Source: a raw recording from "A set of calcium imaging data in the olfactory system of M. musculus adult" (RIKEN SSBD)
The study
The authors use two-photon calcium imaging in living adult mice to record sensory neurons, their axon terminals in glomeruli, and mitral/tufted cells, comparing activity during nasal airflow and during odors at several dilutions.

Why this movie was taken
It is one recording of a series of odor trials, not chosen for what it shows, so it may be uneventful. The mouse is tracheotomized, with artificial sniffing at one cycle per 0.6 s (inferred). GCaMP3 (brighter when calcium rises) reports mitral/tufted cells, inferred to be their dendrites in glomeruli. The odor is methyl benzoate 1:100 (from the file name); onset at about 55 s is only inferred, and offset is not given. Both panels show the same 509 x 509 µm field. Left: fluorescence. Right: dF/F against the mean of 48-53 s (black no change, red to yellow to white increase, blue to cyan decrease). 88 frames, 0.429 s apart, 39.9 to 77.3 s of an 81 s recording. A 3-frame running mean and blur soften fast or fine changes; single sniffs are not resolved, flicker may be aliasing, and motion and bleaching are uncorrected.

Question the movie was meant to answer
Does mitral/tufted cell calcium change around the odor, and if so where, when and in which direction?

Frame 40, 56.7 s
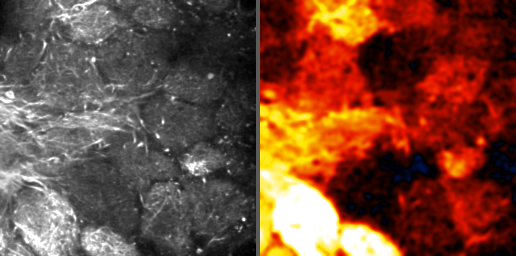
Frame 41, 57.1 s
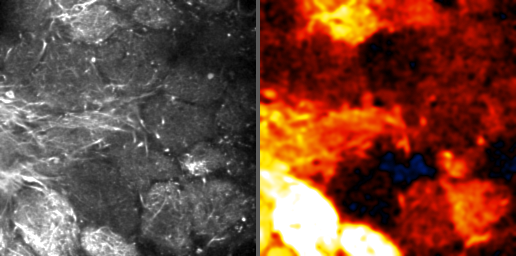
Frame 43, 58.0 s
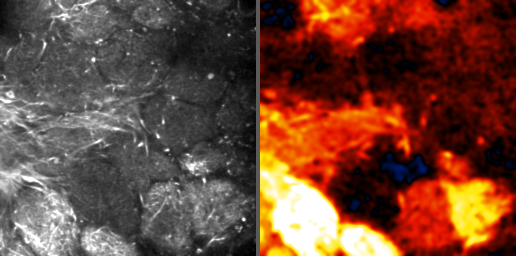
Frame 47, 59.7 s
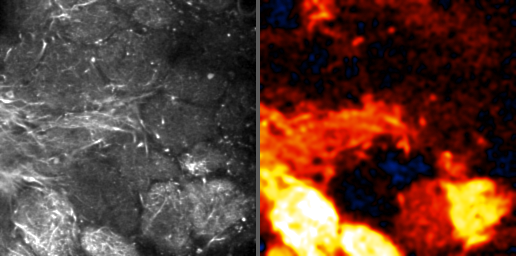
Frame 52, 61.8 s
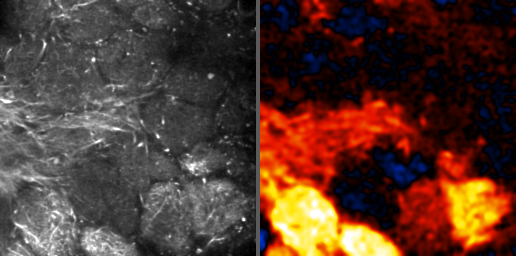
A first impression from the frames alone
One glomerulus responds on a shifted schedule: late rise, long tail, then deep suppression. Frames: mitral/tufted calcium here is near baseline at 56.2 s while the pair is already at the top of the dF/F scale. It fills by 56.7-57.1 s, ranks second by 58.0 s, stays strong at 69.6 s when the pair is almost at rest, crosses baseline at about 72.3 s and settles well below it to the end. Borders stay sharp and, according to the notes, trials 7 and 9 repeat the sequence. Established: GCaMP3 decay is too short to hold calcium this long without drive. Inference: slow odor arrival or clearance at its receptors, or recurrent excitation, followed by depressed input or lasting inhibition. Its undershoot shows that these cells had tonic, perhaps airflow-driven, activity to lose. A delay at onset and an even longer delay at offset look like a slow input filter, but a pure filter would not produce the undershoot.

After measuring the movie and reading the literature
One glomerulus starts late, lingers, then drops below rest
In three of three repeats of the same odor trial in one mouse field, the output-cell dendrites of one odor-processing unit in the olfactory bulb switched on more than a second after the strongest units, stayed active about three seconds longer, and then dropped clearly below their resting calcium level; the cause was not tested.

What could not be tested comes first: there is no blank, other dilution, sensory-terminal image, odor trace or drug trial, and all three movies show one field of one animal. The cause is therefore open.

The observation holds in 3 of 3 trials. In the glomerulus to the right of the branching-dendrite one, mitral/tufted calcium is barely above rest at 56.2 s (+7 to +12%), when one of the two lower-left glomeruli exceeds +200%. It reaches half its peak 1.3-1.5 s after them. At 69.6 s, with the pair back near rest, it stands at +61 to +75%. It crosses baseline at 72.2-72.4 s and stays 30-33% below on the left display scale, nearer 20% on the raw-based panel. The curve repeats with correlation above 0.99. Shifts are at most 0.35 pixel, nothing clips, and the baseline returns by the next trial. Three-frame averaging is far too brief to create these lags. Indicator decay cannot explain the tail.

Three things were added. The plateau steps up by 0.14-0.24 within a frame or two of the pair's collapse, beyond anything in the plateau or before odor, 3 of 3. A second glomerulus at the top also rises late, steps up at offset and undershoots, without the long tail; a scan of 233 tiles found late rise plus undershoot only in these two places. And the branching neighbour rises by 0.15-0.22 as the late one falls.

One earlier claim weakens. The undershoot is flatter than every pre-odor stretch in 3 of 3 trials, but that rests on 7 smoothed frames, and 3-6% of the field is as flat. It fits lost background activity without proving silence. The undershoot itself still implies that resting calcium could fall. Airflow as its source is untested; PMC13116878 reports basal glomerular activity partly driven by airflow.

The reader was right that a slow filter is not enough: a delayed, low-passed copy of the pair misses tail and undershoot by about 30% dF/F each.

I lean toward input-set timing, since slow rises and returns occur in glutamate input and mitral/tufted suppression nearly always accompanies reduced glutamate (PMC8059884). Inhibition probably contributes, given the step at offset. Against inhibition as the main cause, no onset dip is reliable and pre-odor coupling with the neighbour changes sign.

The nearest opened paper, PMC13066794, already reports lasting post-odor suppression of responding glomeruli. What is left is this particular schedule. The likely source paper could not be opened, and its Fig. S4 may plot these trials.

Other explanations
1. Bulbar inhibition shapes onset, offset step and undershoot (about 30% as main cause, likely a contributor). For: step near pair offset here and in the top glomerulus, 3 of 3 trials each; neighbour's opposite rise, 3 of 3. Against: no reliable onset dip (-0.001, -0.024, -0.077); it climbs to its peak while the pair is still high; pre-odor coupling with the neighbour changes sign (-0.32, +0.37, -0.48). Needs GABA block.

2. Partial sensory block at 1:100, with rebound as odor clears (about 10%). For: step at offset. Against: no early transient. Needs dilutions.

3. Intrinsic sustained firing in mitral or tufted cells, then after-suppression (about 7%). Untested.

4. Indicator kinetics: rejected for the tail; the same sensor in the pair falls to about zero within about 2 s.

5. Projection, averaging or excerpting (about 3%). The 3-frame mean blurs edges by under 0.5 s and cannot make 1.4 s or 3 s lags between places in one movie. The display black level can scale the undershoot but not create it, since the raw-based right panel is also negative. The 48-53 s reference is stable (40-44 s mean 0.00 to 0.03). Lateral shift at most 0.35 px, no clipping, baseline recovered between trials. Axial movement is not measured.

6. Pure slow filter of the pair: insufficient; residuals about +0.3 and -0.3.

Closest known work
Nearest: PMC13066794 (passages read). Glomerular M/T dendrite calcium during and after 5 s odors; odor-responding glomeruli are suppressed after offset, others become active, for a long time. Same: seconds-long post-odor suppression of a responding glomerulus. Differs: GCaMP6f and natural stimulation rather than artificial sniffing (the latter from this movie's metadata). Left as new: only this particular schedule, a 1.4 s late rise, a 3 s tail and then the drop, in one glomerulus.

PMC8059884 (passages read): slow rises and slow returns in glutamate input, suppression shared by input and output. Differs: 2-4 s odor.
PMC8578712 (passages read): suppressive M/T responses survive GABA-B block and vanish with glutamate receptor block.
PMC3578271 (passages read): OFF responses in juxtaglomerular neurons; different cells.
PMC13116878 (passages read; abstract): stable basal glomerular activity, partly airflow-driven.
PMC7335155 and PMC6768483, passages read: not a match.

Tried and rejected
- Low-pass plus delay driven by pair B: delay 1.0-1.2 s, tau 0.8-1.4 s, R2 about 0.9; fails on tail and undershoot.
- Onset dip: -0.001, -0.024, -0.077; not robust.
- Flat undershoot as proof of silence: withdrawn as proof; 7 smoothed frames, and 3-6% of tiles and some other regions are as flat.
- Pre-odor coupling with the neighbour: inconsistent sign.
- Post-odor late-branch correlation (-0.75 to -0.94): opposite slow trends, weak evidence.
- Drift, duplicate frames, clipping, bleaching: not responsible.

